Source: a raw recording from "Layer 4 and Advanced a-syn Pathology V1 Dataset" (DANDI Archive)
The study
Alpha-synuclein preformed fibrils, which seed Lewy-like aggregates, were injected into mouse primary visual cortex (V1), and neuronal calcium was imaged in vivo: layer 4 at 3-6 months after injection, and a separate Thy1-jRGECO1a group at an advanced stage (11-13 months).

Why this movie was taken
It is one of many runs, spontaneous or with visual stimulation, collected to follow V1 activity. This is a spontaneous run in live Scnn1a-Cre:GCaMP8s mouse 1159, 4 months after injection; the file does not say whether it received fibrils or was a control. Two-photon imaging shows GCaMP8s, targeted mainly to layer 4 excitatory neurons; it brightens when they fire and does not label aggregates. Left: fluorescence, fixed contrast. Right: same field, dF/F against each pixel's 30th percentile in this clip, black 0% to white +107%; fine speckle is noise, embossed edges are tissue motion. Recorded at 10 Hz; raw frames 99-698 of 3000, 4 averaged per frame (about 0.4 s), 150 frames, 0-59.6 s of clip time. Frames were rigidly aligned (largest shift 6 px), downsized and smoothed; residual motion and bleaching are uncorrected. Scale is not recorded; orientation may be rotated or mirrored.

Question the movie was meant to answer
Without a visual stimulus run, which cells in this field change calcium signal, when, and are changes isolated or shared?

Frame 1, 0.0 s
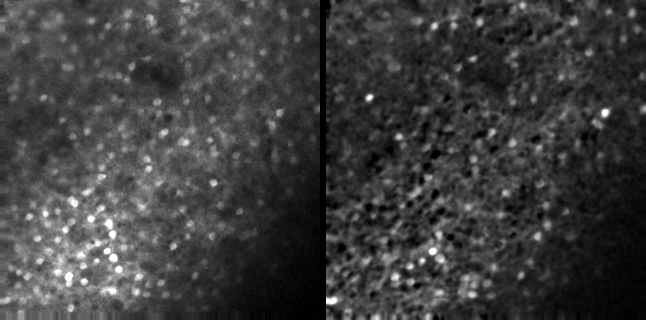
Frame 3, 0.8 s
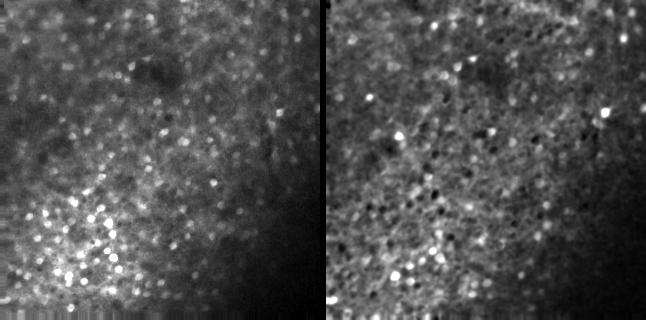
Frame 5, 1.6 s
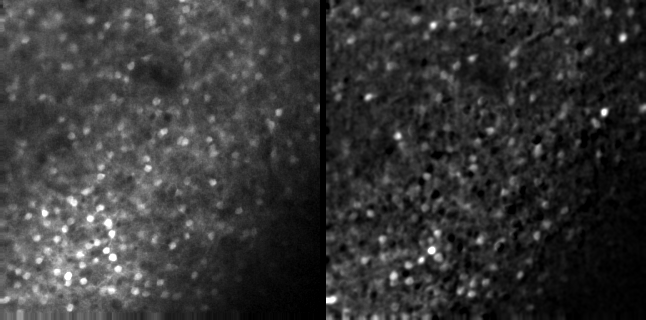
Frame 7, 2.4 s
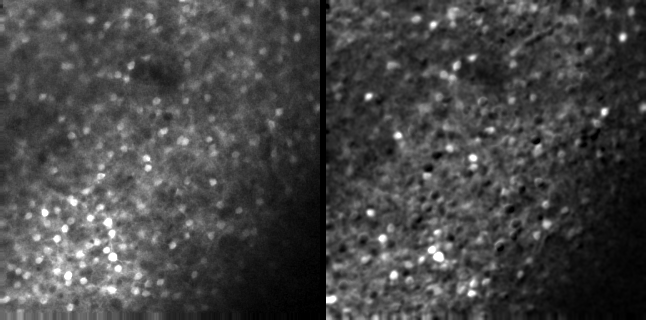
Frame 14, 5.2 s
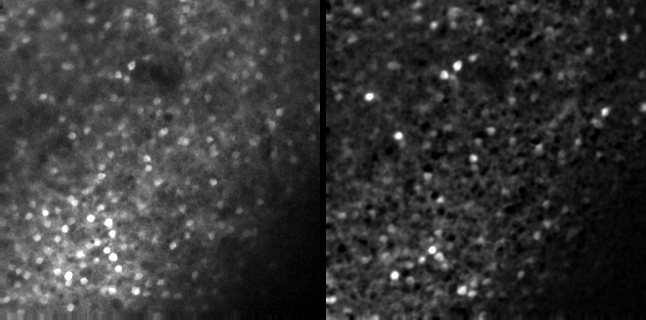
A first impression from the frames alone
Late-active neurons seem to be the same somata that were dark early. Frames: in the close-ups, the soma that surges at 42-44 s appears to lie where a sharp dark soma is seen at 0.0, 15.2 and 15.6 s. The cell raised below it at 48.4-50.8 s appears to lie where a dark soma is seen at 0.0, 0.8 and 13.6 s. Dark here means at or below the cell's own 30th percentile, at times when the field as a whole was brighter than later. Inference: these cells rose slowly against the field's decline, as if moving from near silence to sustained activity over tens of seconds. Slow axial drift bringing them into focus is an equally serious explanation, and a long active spell also raises a cell's own percentile baseline. The match was made by eye.

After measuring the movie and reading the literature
Early "dark" neurons were bright, not silent
Two mouse visual-cortex cells that looked dark early and active later are the same cells throughout, but they were bright all along and looked dark mainly because the rest of the image was fading around them.

The tests that would settle the cause, the full 3000 raw frames and a z-stack or structural channel, could not be run. One result cuts against a pure artefact: the lower cell remains an outlier after the field's decline is removed.

The first reader matched two late-raised neurons to early dark spots and suggested a move from near silence to sustained activity. The match holds for 2 of 2 cells: the positions coincide, and each centroid stays within half a pixel.

Near silence does not hold for either. In fluorescence both are about 900 units against surrounds of 490-560 while they look dark, around the 85th percentile of early brightness. From the first 6 s to 28-39 s the upper cell is unchanged and the lower gains 8%; the median soma loses 20%. The upper cell had already fired at about 6.8 s.

The dark look comes mainly from the display reference, each pixel's own 30th percentile within this excerpt. The field fades by a quarter, so a soma that stays flat looks like a hole. Of the 34 darkest somata, 28 are flat and none rises by over 10%. A synthetic flat soma at each position is darker than the real one; one that follows the field is not dark. Removing the decline cuts strongly dark somata from 54 to 2 of 353. The 5 other movies, whose fields change far less, have none. The upper cell becomes ordinary (27th percentile); the lower does not (0.8th). Excerpting to one minute at the faded start, the percentile baseline and clipping at zero could thus produce the pattern. Frame averaging would not.

The late events differ. The upper surge is a fast, isolated burst (1.73-fold; neighbours 0.89-1.10). The lower cell's spell is within its earlier range.

Whether early darkness foretells activity is not established. Late events occur in 2 of the 34 darkest cells and 9 of 302 others; overlap is not clearly above chance by darkness in any of 6 movies. Against me: negative correlations here and in two other movies (-0.33, -0.40, -0.12), and, by soma/ring ratio, a strong excess in one other movie (28 against 9.2). The darkness correlations share a baseline with the outcome.

Drift remains open as a contributor: structure changes more here than in the 5 other files, and the lower cell's spot narrows slightly, though the field does not sharpen. Why the field fades is untested.

The record reports none of this, and no paper was found. The nearest opened paper, FISSA, already treats surround mixing; slow-baseline subtraction is established. What remains is one cell with a possible modest rise.

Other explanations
1. Slow axial drift: about 25% as a contributor, about 5% as sufficient. For: fine structure changes gradually (first-to-last correlation 0.89 with active cells masked; low-activity pixels 0.79 against 0.84-0.98 in the 5 other files; the lower cell's spot narrows from 2.26 to 2.10 px and its centre shifts about 0.4-0.5 px). Against: field fine/coarse ratio constant at about 0.28; width ratio 0.999, unrelated to trend (rho 0.00); no structural step at 41 s. Sharpness cannot exclude drift, since cells can leave and enter the plane together; the deciding test, a z-stack or structural channel, is unavailable.
2. Genuine slow rise hidden by field-wide loss: about 20% for the lower cell, about 5% for the upper. For: at neuropil weight 0.7, mid/early is 1.33 (98.5th percentile) and 1.11 (93rd); the lower cell survives detrending. Against: 1.08 to 1.56 for the lower cell depending on weight; neither cell began near silence.
3. Burst inflating its own baseline: small. Dropping frames 101-130 moves the 30th percentile 901 to 870 and 898 to 897.
4. Early darkness predicts late activity: mixed, not established. Against: darkest 34 have 2 late events >=0.34 (others 9 of 302); on the recomputed dF/F, 0 of 34; 15% overlap 11 against 8.0, p=0.21; E gives rho +0.16. For: rho -0.33 here and Fisher p=0.02 at one of three cutoffs (4 of 51 against 4 of 285; 0.11 and 0.06 at the others); rho -0.29 here in the repeat, -0.40 in rec_16239002, -0.12 in rec_16239213; E overlap 12 against 8.0 here (p=0.07) and 28 against 9.2 in rec_16239320. D and late dF/F share a baseline and any slow trend.

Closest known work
Nearest opened: PMC5823956 (FISSA; passages): soma traces mix with surrounding neuropil, and subtracting the surround can give negative signals. Differs: about decontamination, not a percentile dF/F movie with a fading field. PMC8643497 (passages): in vivo cortical calcium imaging in an alpha-synuclein seeding model; corrects neuropil and subtracts a sliding 8th percentile, a slow-trend step this movie lacks. PMC7318612 (abstract passages): axial shifts of several microns alter small-structure signals in awake V1; synapses, not somata. PMC12119086 (search opening only): hemodynamic occlusion, untested lead. Left as new: nothing beyond one outlier cell of unknown cause.

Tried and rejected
Different positions (centroids stable). Burst-inflated baseline (3.4% at most). Focus gain (no field-wide sharpening; drift itself not excluded). Plane step at 41 s (none with active cells masked). Same field in same-mouse files (no alignment). Early-dark to late-active rule (tests disagree, see rivals). Corrected on review: I had said the two late-event cells among the darkest 34 were probably the selected pair. The ranks show the upper cell and a different cell at (33,202); the lower cell falls just under the cutoff (0.339). Could not be run: all 3000 raw frames, z-stack or structural channel, known neuropil weight. Limits: 8-bit display-derived intensity, estimated dark level, 4-frame averaging, 60 s of a 300 s run.

